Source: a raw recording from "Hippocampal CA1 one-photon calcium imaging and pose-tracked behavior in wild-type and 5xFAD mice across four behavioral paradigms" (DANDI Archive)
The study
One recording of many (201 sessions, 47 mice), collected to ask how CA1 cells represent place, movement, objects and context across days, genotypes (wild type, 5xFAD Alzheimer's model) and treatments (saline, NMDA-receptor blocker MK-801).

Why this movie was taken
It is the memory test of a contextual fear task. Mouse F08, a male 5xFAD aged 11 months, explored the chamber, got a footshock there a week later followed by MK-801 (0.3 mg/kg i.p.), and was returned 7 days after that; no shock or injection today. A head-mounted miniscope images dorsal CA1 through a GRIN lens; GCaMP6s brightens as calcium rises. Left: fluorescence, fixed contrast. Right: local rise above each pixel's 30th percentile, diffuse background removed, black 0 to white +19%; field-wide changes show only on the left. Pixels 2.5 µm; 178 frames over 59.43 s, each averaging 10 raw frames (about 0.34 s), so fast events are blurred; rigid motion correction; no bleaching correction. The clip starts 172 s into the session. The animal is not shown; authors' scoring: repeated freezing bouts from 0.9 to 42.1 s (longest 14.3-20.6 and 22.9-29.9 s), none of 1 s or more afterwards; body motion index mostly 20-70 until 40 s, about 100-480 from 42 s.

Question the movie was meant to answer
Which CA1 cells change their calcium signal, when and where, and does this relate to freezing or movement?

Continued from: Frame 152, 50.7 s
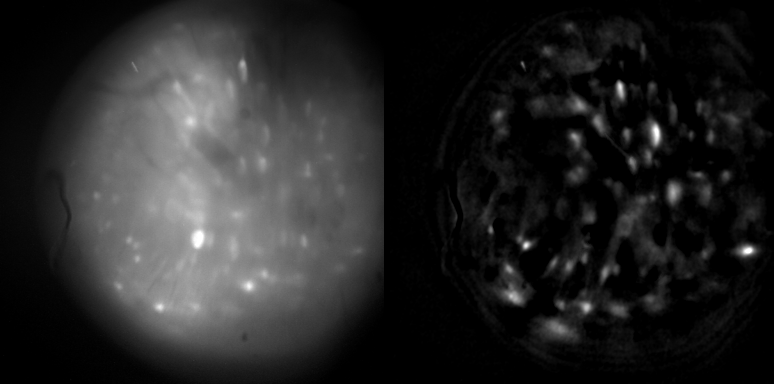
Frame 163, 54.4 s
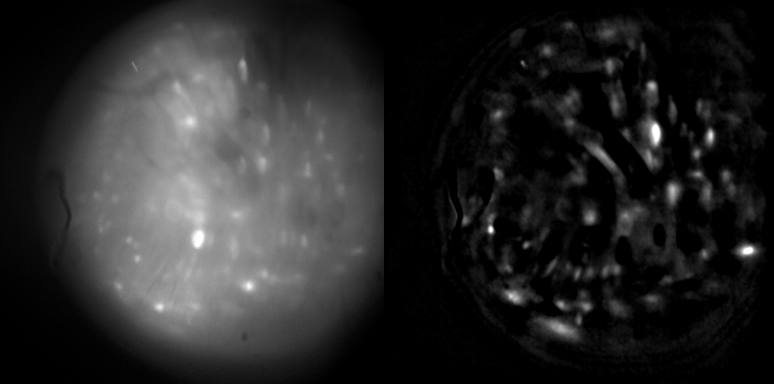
CA1 keeps the cluster beyond the dark streak active during movement, adding cells in sequence rather than as one population burst. The strongest elongated cell stays raised from its earlier burst. A neighbour brightens by 51.4 s, holds for about 1.5 s, then fades by 54.4 s as calcium clears. A cell farther from the streak jumps by 51.7 s and eases only slowly. The strongest cell then brightens again at 53.7-54.4 s, probably with renewed spiking. The outermost right cell stays high in the same place, suggesting repeated firing rather than one burst. A patch left of the streak peaks at 51.4 s while the streak is at rest, so it may be a short burst.

Near the lower margin, a compact cell jumps at 52.0 s and is fading by 53.1 s, a likely brief burst. It lies where the lower-left soma's neighbour fired at 0.3 s and again at 3.4 s, so it is a second cell active both in immobility and in movement.

The bar beside the streak returns from 53.1 s and is full by 53.7 s, when the shadow jumps. Only signals bordering it, and the spot at the left rim, where the edge has moved by a micrometre or two, are insecure.

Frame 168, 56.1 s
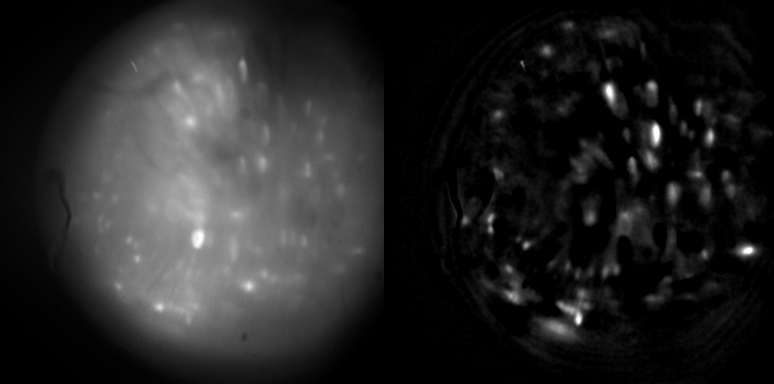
CA1 keeps adding single-cell bursts to the active cluster beyond the dark streak as the mouse moves. The cell just below the strongest one climbs by 55.1 s, while the bar beside the streak is still present, then eases by 56.1 s. This fits a short burst with slow calcium clearance. The strongest cell and the outermost right cell stay high throughout, probably through continued spiking, although the display ceiling hides any smaller changes.

At 55.4 s the bar collapses within one frame as the shadow moves back. A small cell beside the streak appears in that frame where the shadow had lain, so it was probably uncovered rather than newly firing. The compact cell near the lower margin, the one that fired at 52.0 s, jumps again then. It lies far from the streak and stays raised, making it a credible second burst.

At 56.1 s the elongated soma near the streak's upper end, which brightened at 44.7 s, jumps after the shadow has settled. This favours calcium entry, though one frame cannot exclude refocusing.

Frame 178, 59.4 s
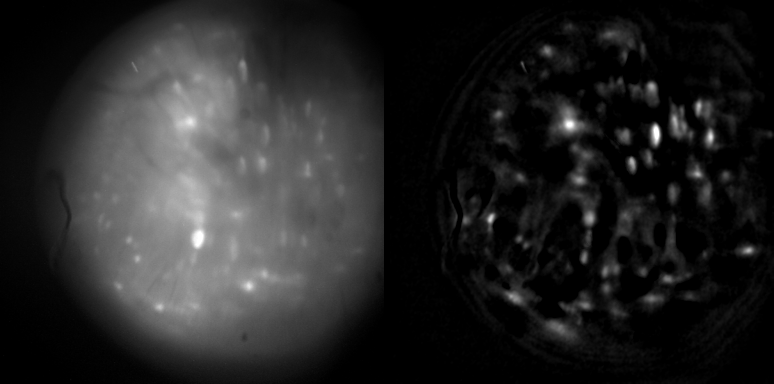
CA1 ends the clip with the cluster beyond the dark streak still active during movement, while earlier bursts elsewhere run down. The strongest cell stays high, whereas the outermost right cell dims steadily from 57.8 s and the compact cell near the lower margin fades by 58.4 s, as calcium clears when spiking slows or stops. At 59.4 s a soma left of the streak jumps in both views with a broad halo, perhaps a burst with scattered light or surrounding neuropil; the streak has just returned, but this soma lies clear of it.

The small cell beside the streak disappears under the shadow at 57.8 s and returns by 58.4 s, supporting covering and uncovering rather than spiking. The elongated soma that jumped at 56.1 s fades, and tissue near it shifts by about 2 µm, so its late shape is less secure.

Across the minute, individual CA1 cells fired in turn during both freezing and movement, at least three of them in both. Diffuse fluorescence rose as freezing ended and stayed 15-20% higher. The cluster became prominent only during movement, but nearly all cells there gained contrast together, so a change of focus or background may have helped, and one transition cannot establish movement coding or fear memory.

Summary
Dorsal CA1 pyramidal cells fire sparsely under inhibition. Spikes admit calcium, which GCaMP6s reports with slow decay. Through repeated freezing (13 bouts, 0.9-42.1 s), small sets of cells burst in turn, mainly in the lower field. Several bursts lit thin processes that faded before their somata. The closest approach to coordination came at 30.9 s, when two right-side cells surged within one frame, half a second into a freeze.

As freezing ended, diffuse fluorescence rose everywhere, by 16% between 42.0 and 43.6 s, and stayed 15-20% up. Lower-field cells ran down over the next seconds, and from 48 s a cluster beyond a dark streak became active and persisted to 59.4 s. At least three cells fired in both states: the outermost right cell (1.7 and 46-59 s), a lower-margin cell (0.3, 3.4, 52.0 and 55.4 s) and an upper-field soma (14.8, 32.6 and 43.3 s).

The streak jumped about 20 µm and back repeatedly, also during freezing, with remote round shadows but not with the cells. It is probably a shadow in the light path, not a vessel or moving tissue.

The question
Partly. The movie shows which cells changed and when. Freezing was neither silent nor synchronous, and no switch recurred at bout boundaries. The clearest behavioural correlate is the diffuse brightness, which followed body motion here (r = 0.88 over 2 s bins) and, less tightly, in five other clips from this dataset, including wild-type mice (r = 0.56-0.79). It is therefore not specific to this mouse, genotype or memory test, and it may mix neuropil calcium with blood-volume or focus changes. For single cells the relation stays unresolved: there is one sustained change to movement, the cluster became prominent about 6 s after it, and place, elapsed time or focal plane could explain it equally well. Memory, genotype and MK-801 effects cannot be judged.

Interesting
1. Active cells moved from the lower field to beyond the streak. Neighbours might share input, but two-photon work found no anatomical clustering of CA1 place cells (PMC12933062), and almost every cell there gained contrast together, including its resting floor. A tilt in focus or leakage of the brighter background is at least as likely, although single abrupt bursts (49.4, 51.7 s) are probably real. Confidence in the change is high, in a neural cause low to moderate. Test: compare many freeze-movement transitions, with an activity-independent fluorophore as reference.

2. Diffuse fluorescence also swelled and ebbed by about 3% roughly every 2 s, nearly in phase across most of the field. Breathing, blood volume or rhythmic population input could cause it; confidence in any one is low, and faster rhythms could alias at this frame rate. Test: record respiration, and image at the raw frame rate.

3. Processes brightened with somata and faded sooner, repeatedly near the lower-left soma. Back-propagating spikes could fill dendrites that clear calcium quickly. Confidence is moderate, because ownership is uncertain and axons or crossing dendrites are possible. Test: two-photon imaging of sparsely labelled cells.

4. The brightest soma kept a high baseline yet rose only modestly (15.4-18.5 s). It might overexpress GCaMP, be an interneuron, or hold raised resting calcium, as reported in neurites around plaques in other amyloid models (PMC5361864). Confidence in any one is low. Test: ratiometric or lifetime calcium imaging, then plaque and cell-type staining, with wild-type comparison.

